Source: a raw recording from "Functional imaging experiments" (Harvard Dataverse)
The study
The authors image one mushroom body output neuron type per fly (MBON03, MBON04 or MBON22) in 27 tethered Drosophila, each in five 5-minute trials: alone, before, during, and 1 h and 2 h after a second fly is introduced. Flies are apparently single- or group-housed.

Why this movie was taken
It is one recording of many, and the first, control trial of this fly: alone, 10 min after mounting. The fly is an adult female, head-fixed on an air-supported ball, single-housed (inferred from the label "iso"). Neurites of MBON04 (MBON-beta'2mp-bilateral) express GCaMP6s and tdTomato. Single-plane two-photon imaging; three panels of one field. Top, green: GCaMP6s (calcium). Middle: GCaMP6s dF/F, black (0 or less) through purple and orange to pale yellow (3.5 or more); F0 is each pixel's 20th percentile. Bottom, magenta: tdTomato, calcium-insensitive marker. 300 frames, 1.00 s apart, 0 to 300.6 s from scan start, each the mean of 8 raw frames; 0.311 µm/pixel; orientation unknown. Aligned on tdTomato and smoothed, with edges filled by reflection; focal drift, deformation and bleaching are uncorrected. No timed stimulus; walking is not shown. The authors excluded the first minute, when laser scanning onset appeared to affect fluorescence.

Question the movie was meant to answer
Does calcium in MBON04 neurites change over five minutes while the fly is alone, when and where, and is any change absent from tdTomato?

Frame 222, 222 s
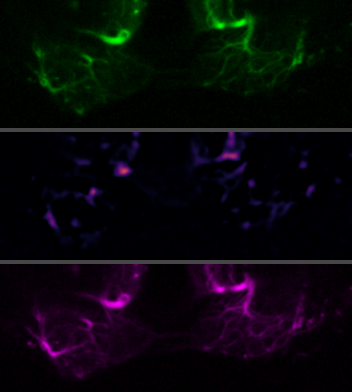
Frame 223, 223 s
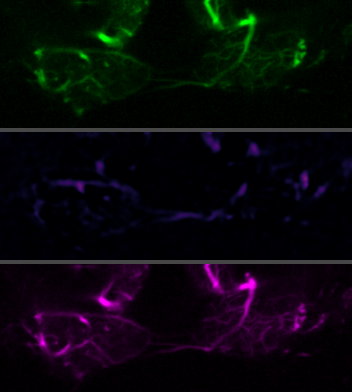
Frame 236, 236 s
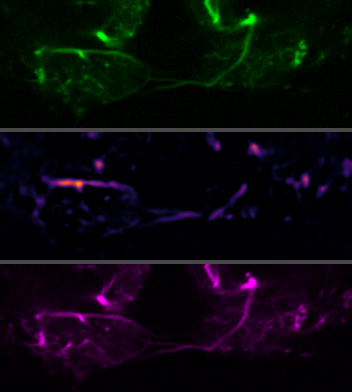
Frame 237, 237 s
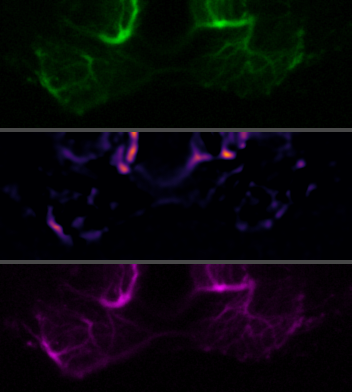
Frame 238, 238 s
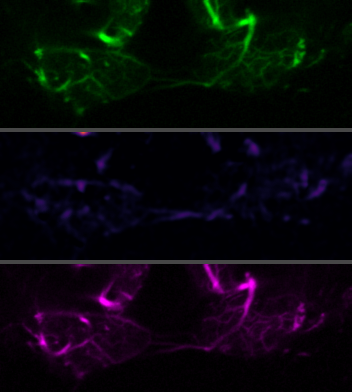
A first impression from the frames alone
MBON04 calcium is raised in both hemispheres when the brain springs back from a jerk. Seen: after about 23 s of quiet, the tissue leaves its depth at 237 s (looped medial neurites and an arched strand in both markers) and returns at 238 s. The same commissural path is then in view as at 236 s, but a diffuse dF/F covers both arbors. My measurements put arbor GCaMP6s about 12% above the quiet stretch with tdTomato 2-3% dimmer. By 240 s dF/F is fainter. Established: GCaMP6s rises and decays over about a second or more, so a burst during the jerk would still show at 238 s. Inference: a motor command, reafferent or arousal signal recruits an output neuron usually described in terms of learned valence, without a social partner or timed stimulus. The 154 s and 249 s rises also begin with tissue shifts.

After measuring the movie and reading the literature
Quiet fly neuron reactivates as brain moves
In one fly, a memory-centre output neuron did brighten for about three seconds after a brain jerk, but most jerks bring no brightening; instead, 10 of 11 quiet spells of this neuron ended as the brain shifted, usually slightly.

The deciding tests could not be run: there is no body or ball trace here, no GFP/tdTomato fly and no second MBON04 fly. All counts come from five trials of one animal.

The reported brightening is real. After a one-second brain excursion at frame 237, GCaMP6s relative to tdTomato stands 10-13% above median in both fine arbors and fades over about three seconds. It is there against frames with nearly identical tdTomato images, and under every display correction tried. Medial neurites of equal brightness in the same field do not rise. Alignment, smoothing or averaging eight raw frames could distort frame 237 itself, but would not readily give a three-second decay confined to the arbors; a movement artefact in the ratio is unlikely, not excluded.

The jerk as cause is not supported as a general rule. Only 16 of 51 jerks are followed by a comparable rise: 1 of 7 in this movie, 9 of 15 in the trial one hour after a second fly entered. In this movie 1 of 7 rises has a jerk beside it, and the larger rise at 250-252 has none. Pooled, jerks are followed by a 3.5% rise, but matching for the level before the jerk leaves 0.8 +/- 0.9%. The one-hour trial is the exception, with a 5.7% excess, so a state-dependent effect remains possible.

What repeats better is the quiet stretch. MBON04 goes flat for 9-55 s in 4 of 5 trials, and 10 of 11 such stretches end with top-decile tissue movement, where time shifts give 3.3 and never 10. Rise onsets coincide with movement in the same direction in all five trials, but significantly in only three. Three findings limit this. Exits carry jerk-sized movement no more than chance (3 of 11). One exit has no movement. And a stretch ends by definition when the ratio changes, so exits and rises are partly the same test. Twelve of 15 jerks inside quiet stretches bring no rise.

My reading, inferred, is that the rise at 238 marks a change of the fly's state that also moves the brain. The nearest opened work shows calcium rising brain-wide with walking; activating this MBON class suppresses sleep, and dopamine neurons that promote waking excite it. Left as new is only the observation, in one fly, that MBON04 quiet stretches end as the brain moves. I found neither the source paper nor a report of it. Treadmill traces from the archive, across MBON04 flies, and a GFP control would decide.

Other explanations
1. Jerk-linked recruitment (motor, reafferent or arousal; first reader's view), perhaps only in some states. About 0.25.
For: pooled rise +0.035 over 51 jerks (0 of 2000 shifts as large), +0.031 after plane regression; after-1h +0.057 beyond starting level (0 of 500 shifts), and 10 of 13 rises there have a jerk within -2 to +1 frames.
Against: 35 of 51 jerks have no rise over 0.06; matched for pre-jerk ratio the pooled excess is +0.008 +/- 0.009, alone -0.054, before -0.024; this matching may overcorrect, since its comparison frames can hold small movements. In alone, 1 of 7 jerks has a rise and 1 of 7 rises has a jerk. No dependence on jerk size (rho 0.13, p 0.35).

2. Optical artefact of plane, deformation, or averaging of 8 raw frames. About 0.1.
For: rigid registration only; plane explains 22% of ratio variance in this movie; left medial neurites move slightly the other way, -0.04 to -0.06.
Against: plane-matched frames, a 3 s decay in a stable plane, brightness-matched medial neurites in the same field. Not formally closed without GFP/tdTomato.

3. Coincidence of independent transients and movement. About 0.05. Against: checks. A single event cannot exclude it.

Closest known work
Nearest: PMC10168698 (Aimon 2023), passages opened. Calcium rises in all brain regions with walking, not rest or grooming. Same: activity rising with behaviour in a fly brain. Differs: the passages read do not single out MBON04. Left as new here: flat stretches in MBON04 arbors that end as the brain moves, in one fly, behaviour unseen.

PMC4273436 (Aso 2014), passages opened: activating drivers covering MBON-gamma5beta'2a/beta'2mp/beta'2mp_bilateral suppresses sleep. Same cell class; no calcium at movement, and drivers cover several types.

PMC4637407 (Sitaraman 2015), passages opened: PAM dopamine neurons raise calcium in these MBONs. A possible route; stimulation of PAM neurons while MBONs were imaged, behaviour not measured.

PMC4416108 (Owald 2015), passages opened: odour-evoked calcium in dendrites and boutons of MBON-beta'2mp. Differs: evoked, a related cell type.

PMC7606933 (bumblebee), passages opened: mushroom body extrinsic neuron firing follows walking speed and behavioural state. Differs: species, unidentified cells.

PMC12214772, passages opened: brain motion confounds fluorescence and needs correction from a calcium-insensitive channel.

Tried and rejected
- New plane, display gamma, background or brightness as the source of the 238 rise: rejected. Medial neurites are less dynamic throughout (slope 0.05-0.53 on the arbor ratio), so they are an imperfect control.
- Plane regression: explains 22% (alone), 14% (before) and none (during, after-1h, after-2h) of ratio variance; effects shrink but remain.
- General jerk trigger: 16 of 51 jerks; lost under level matching except in after-1h.
- Jerk-averaged change in this movie, jerks over 0.03: -0.003, n=16.
- Continuous motion-to-ratio correlation, lags 0-2: no positive link in alone (p 0.38-0.86) or before (negative), weak in during (p 0.016 at lag 1), clear in after-1h (r 0.27-0.28), so the measure can find a case.
- Jerk-sized movement at quiet exits: 3 of 11, chance.

